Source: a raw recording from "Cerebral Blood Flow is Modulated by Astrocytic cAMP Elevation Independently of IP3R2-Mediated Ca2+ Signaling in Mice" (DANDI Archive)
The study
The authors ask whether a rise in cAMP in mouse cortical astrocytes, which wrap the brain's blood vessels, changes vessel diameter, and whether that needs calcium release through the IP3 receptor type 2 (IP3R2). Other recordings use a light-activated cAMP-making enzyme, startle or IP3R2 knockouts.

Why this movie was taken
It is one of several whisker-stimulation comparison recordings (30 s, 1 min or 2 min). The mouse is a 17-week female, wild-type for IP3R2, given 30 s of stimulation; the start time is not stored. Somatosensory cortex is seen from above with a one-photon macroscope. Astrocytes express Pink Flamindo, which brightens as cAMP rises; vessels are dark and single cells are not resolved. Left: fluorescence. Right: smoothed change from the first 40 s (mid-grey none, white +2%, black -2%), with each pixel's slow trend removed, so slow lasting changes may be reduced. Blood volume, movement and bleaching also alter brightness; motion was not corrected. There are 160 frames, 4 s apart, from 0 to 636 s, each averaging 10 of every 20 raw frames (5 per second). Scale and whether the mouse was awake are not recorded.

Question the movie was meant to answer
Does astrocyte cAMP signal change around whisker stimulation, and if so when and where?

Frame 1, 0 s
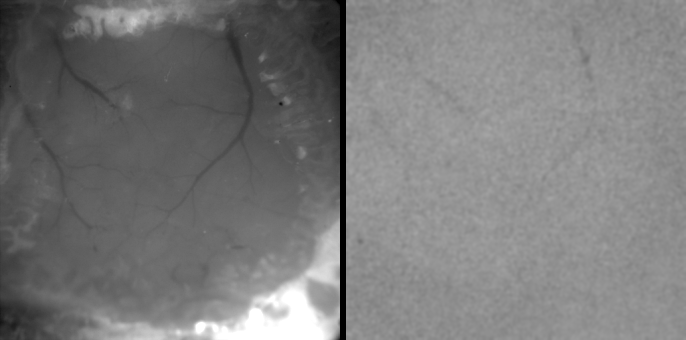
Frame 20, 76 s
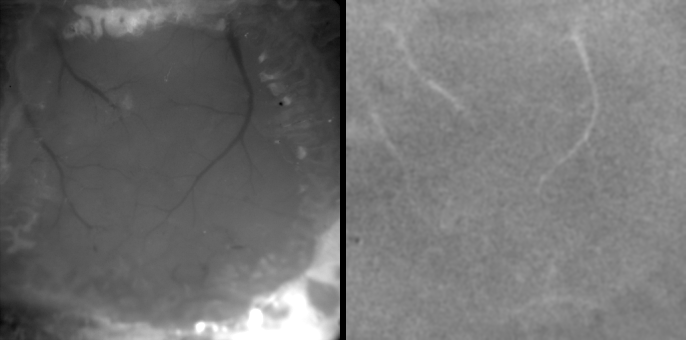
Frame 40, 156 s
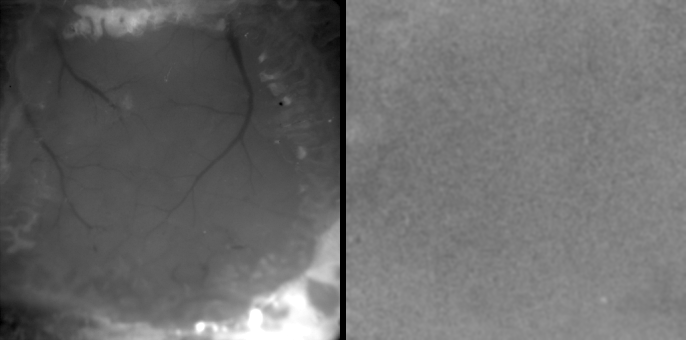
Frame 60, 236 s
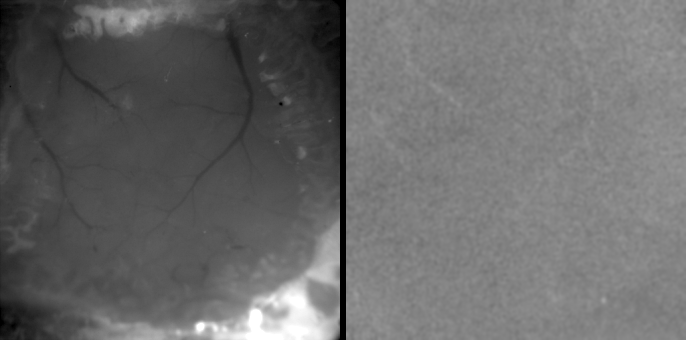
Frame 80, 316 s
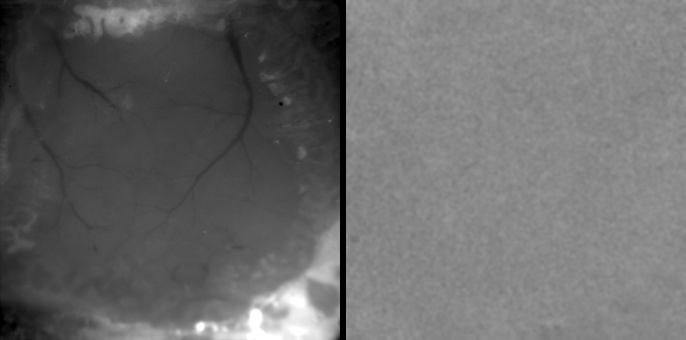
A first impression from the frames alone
All visible surface trunks brighten together near probable whisker-stimulus onset, and none darkens. At 72 s every large trunk is bright against its flanks, and the thin side branch is also faintly traced. Extra blood from whisker-evoked dilation should darken at least some surface vessels, yet no vessel in the sheets does. Brightening means the vessels absorb less light. One explanation is rapid, widespread narrowing, for example by noradrenaline during arousal. Another is better-oxygenated blood if the trunks are veins. A vessel-wide response of this sign bears on the study's question about astrocytes and vessel diameter. It also means that local brightness near vessels cannot be read as cAMP.

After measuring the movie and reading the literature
Surface vessels pale as whisker stimulation probably begins
At about 68 seconds, in five of six recordings, the dark vessels on the mouse brain surface suddenly absorb about 2 to 4 percent less light without measurable narrowing, most simply because blood in veins becomes better oxygenated, although oxygen was not measured.

What is not known comes first. No stimulus log, unstimulated recording, artery label or second wavelength exists here, so the cause of the change is inferred.

Surface vessels look dark because blood absorbs the astrocytes' fluorescence. Between 64 and 68 s they abruptly become paler: the right trunk, both left trunks and the side branch. It is the largest upward step in this recording. No segment of 16 darkens significantly here, and none of 115 across six movies, though only 52 brighten significantly. The first reader's observation holds, one frame late of its stated start.

Four of the five other movies show the same paling at the same time; 440 does not, once drift is allowed for. The five responding movies cover two brain windows. The stimulus link rests on the three longer stimulations: vessel contrast drops 60, 120 and 120 s after onset and ends below its starting level, with or without trend removal. In the 30 s movies, including this one, the later decline cannot be told from simple fading.

Is the vessel narrower, or its blood paler? Corrected for drift, absorption falls by 2.2-2.6% here and 1.8-3.9% in the other four responding movies, while the detrended width stays within -0.19 to +0.13%. Artificial narrowing injected into two of the movies shrank the width by about 0.7% for each 1% of lost absorption, so narrowing of the resolved trunks is disfavoured. It is not excluded in thin or heavily blurred vessels. Blur would widen the profile and small shifts or added light are too weak; sharp bright structures do not blur. A cAMP rise around vessels fits poorly: the change is centred on the vessels and starts within one frame, whereas Pink Flamindo in vivo responds slowly (PMC6981284).

The simplest account is that venous blood becomes better oxygenated during functional hyperaemia, since oxygenated blood absorbs less at 560 nm (established knowledge). I put this at 65%. Fewer red cells or less haemoglobin in the veins would look the same, and a brief venous haemoglobin fall at locomotion onset is published (PMC11931294). The first reader named both narrowing and oxygenation; the evidence favours the second. Extra flow need not darken a vessel if its blood is better oxygenated.

Blood-driven changes in fluorescence are well documented (PMC12119086; PMC11177117), so this is a new case of a known effect. Its use is a warning: brightness at vessels, and part of the 0.3% tissue rise, cannot be read as cAMP uncorrected. The source paper could not be found.

Deciding tests: two-wavelength reflectance, artery labelling, sham trials, and a cAMP-insensitive red protein.

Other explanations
1. Narrowing, about 15%. For: pale vessels, arousal possible. Against: detrended width is -0.19, -0.13, -0.02, -0.17, +0.13% (null SD 0.12-0.17) in the five responding movies; injected edge-narrowing gives a width change about 0.7 times the absorbance change, so about -1.3 to -2.8% was expected. Not excluded: a check, for a 5.8% loss at the strongest assumed blur, predicts only -0.44% on the right lower trunk, hence about -0.2% for the corrected loss; thin vessels could narrow unseen. The slight width gains in undetrended fits (435 +0.71%) are within the wider null range (maximum 0.84), so dilation is not shown either.
2. Less haemoglobin in the veins (haematocrit or depth), about 13%. Not testable at one wavelength; a venous total-haemoglobin fall at locomotion onset is published (PMC11931294).
3. Motion or defocus, under 2%. Blur of 0.5 px gives a 2.3-2.9% loss but widens by 2.8-2.9%; a 0.05 px shift gives only 0.5-0.7%; bright structures do not blur.
4. Added light or surface fluorescence, about 2%. Adding 0.3% light gives a 0.3% loss; the main tissue rise is 0.30% against a 2.2-2.6% loss. In 437 and 435 mean tissue change is -0.02 and -0.05% while vessels still pale.
5. Perivascular cAMP, about 3%. The change is centred on vessels and starts within one 4 s frame; in Pink Flamindo two-photon work 3-5 s noradrenergic stimulation gave no significant rise and more than 10 s was needed (PMC6981284). Its kinetics near vessels were not tested here.

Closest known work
Nearest opened: PMC12119086 (passages): vessel calibre and blood oxygenation act as a time-varying occluder of fluorescence in mouse cortex, in widefield too. Same kind of effect; GFP, visual and locomotor stimuli, emphasis on vessel cross-section. Left as new: the red cAMP sensor case, resolved vessel by vessel, with loss of absorption at unchanged width and duration-dated reversal in 3 long recordings.
PMC11177117 (opened, passages): whisker air puffs, red and green sensors; states that hyperaemia raises net blood oxygenation and modulates fluorescence. Passages read do not describe vessel paling or offset reversal.
PMC11931294 (opened, passages): early total-haemoglobin fall in large draining veins at locomotion; supports rival 2.
PMC6981284 (opened, passages): slow astrocyte Pink Flamindo; two-photon cells.
PMC3681769 (opened, passages): whisker stimulation raises flow in wild-type and IP3R2 knockout mice.
PMC10487464 (opened, passages): red macroscope imaging of pial arterioles with labelled plasma in awake mice.
PMC5759369 (search result only): corrects green fluorescence for haemoglobin absorption.

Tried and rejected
Withdrawn after checking: (a) absorbance -4.35% (main) and -2.45% (440), which included pre-onset drift; (b) 'five of five movies repeat', now four of five; (c) 'drops below baseline at stimulus end in all six': in the 30 s movies the down-step at frame 26 (-1.3 to -1.6) is no bigger than in the 2 min movies at the same frame (-1.2), where stimulation continues, so it may be fading; the undetrended levels end above, not below, baseline (+1.3 to +3.0), and the main movie's detrended level is only -0.28. Also contrary: 437 has a down-step of -1.09 at frame 48 with no stimulus end there.
Processing: the undetrended left panel shows the onset step in 5 movies too, so trend removal did not create it, but it did create the apparent undershoot in the 30 s movies. The first 40 s reference cannot produce a step at 68 s. Averaging 10 of every 20 frames leaves 2 s gaps and limits timing to about 4 s; 8-bit, smoothed panels limit width precision.
Dropped: first mask with bone edges; segment overlay in a check (colours absent); 442 side-branch fit (FWHM 15.6 px). Onset versus offset maps against a shared baseline correlate only -0.02 to -0.57.

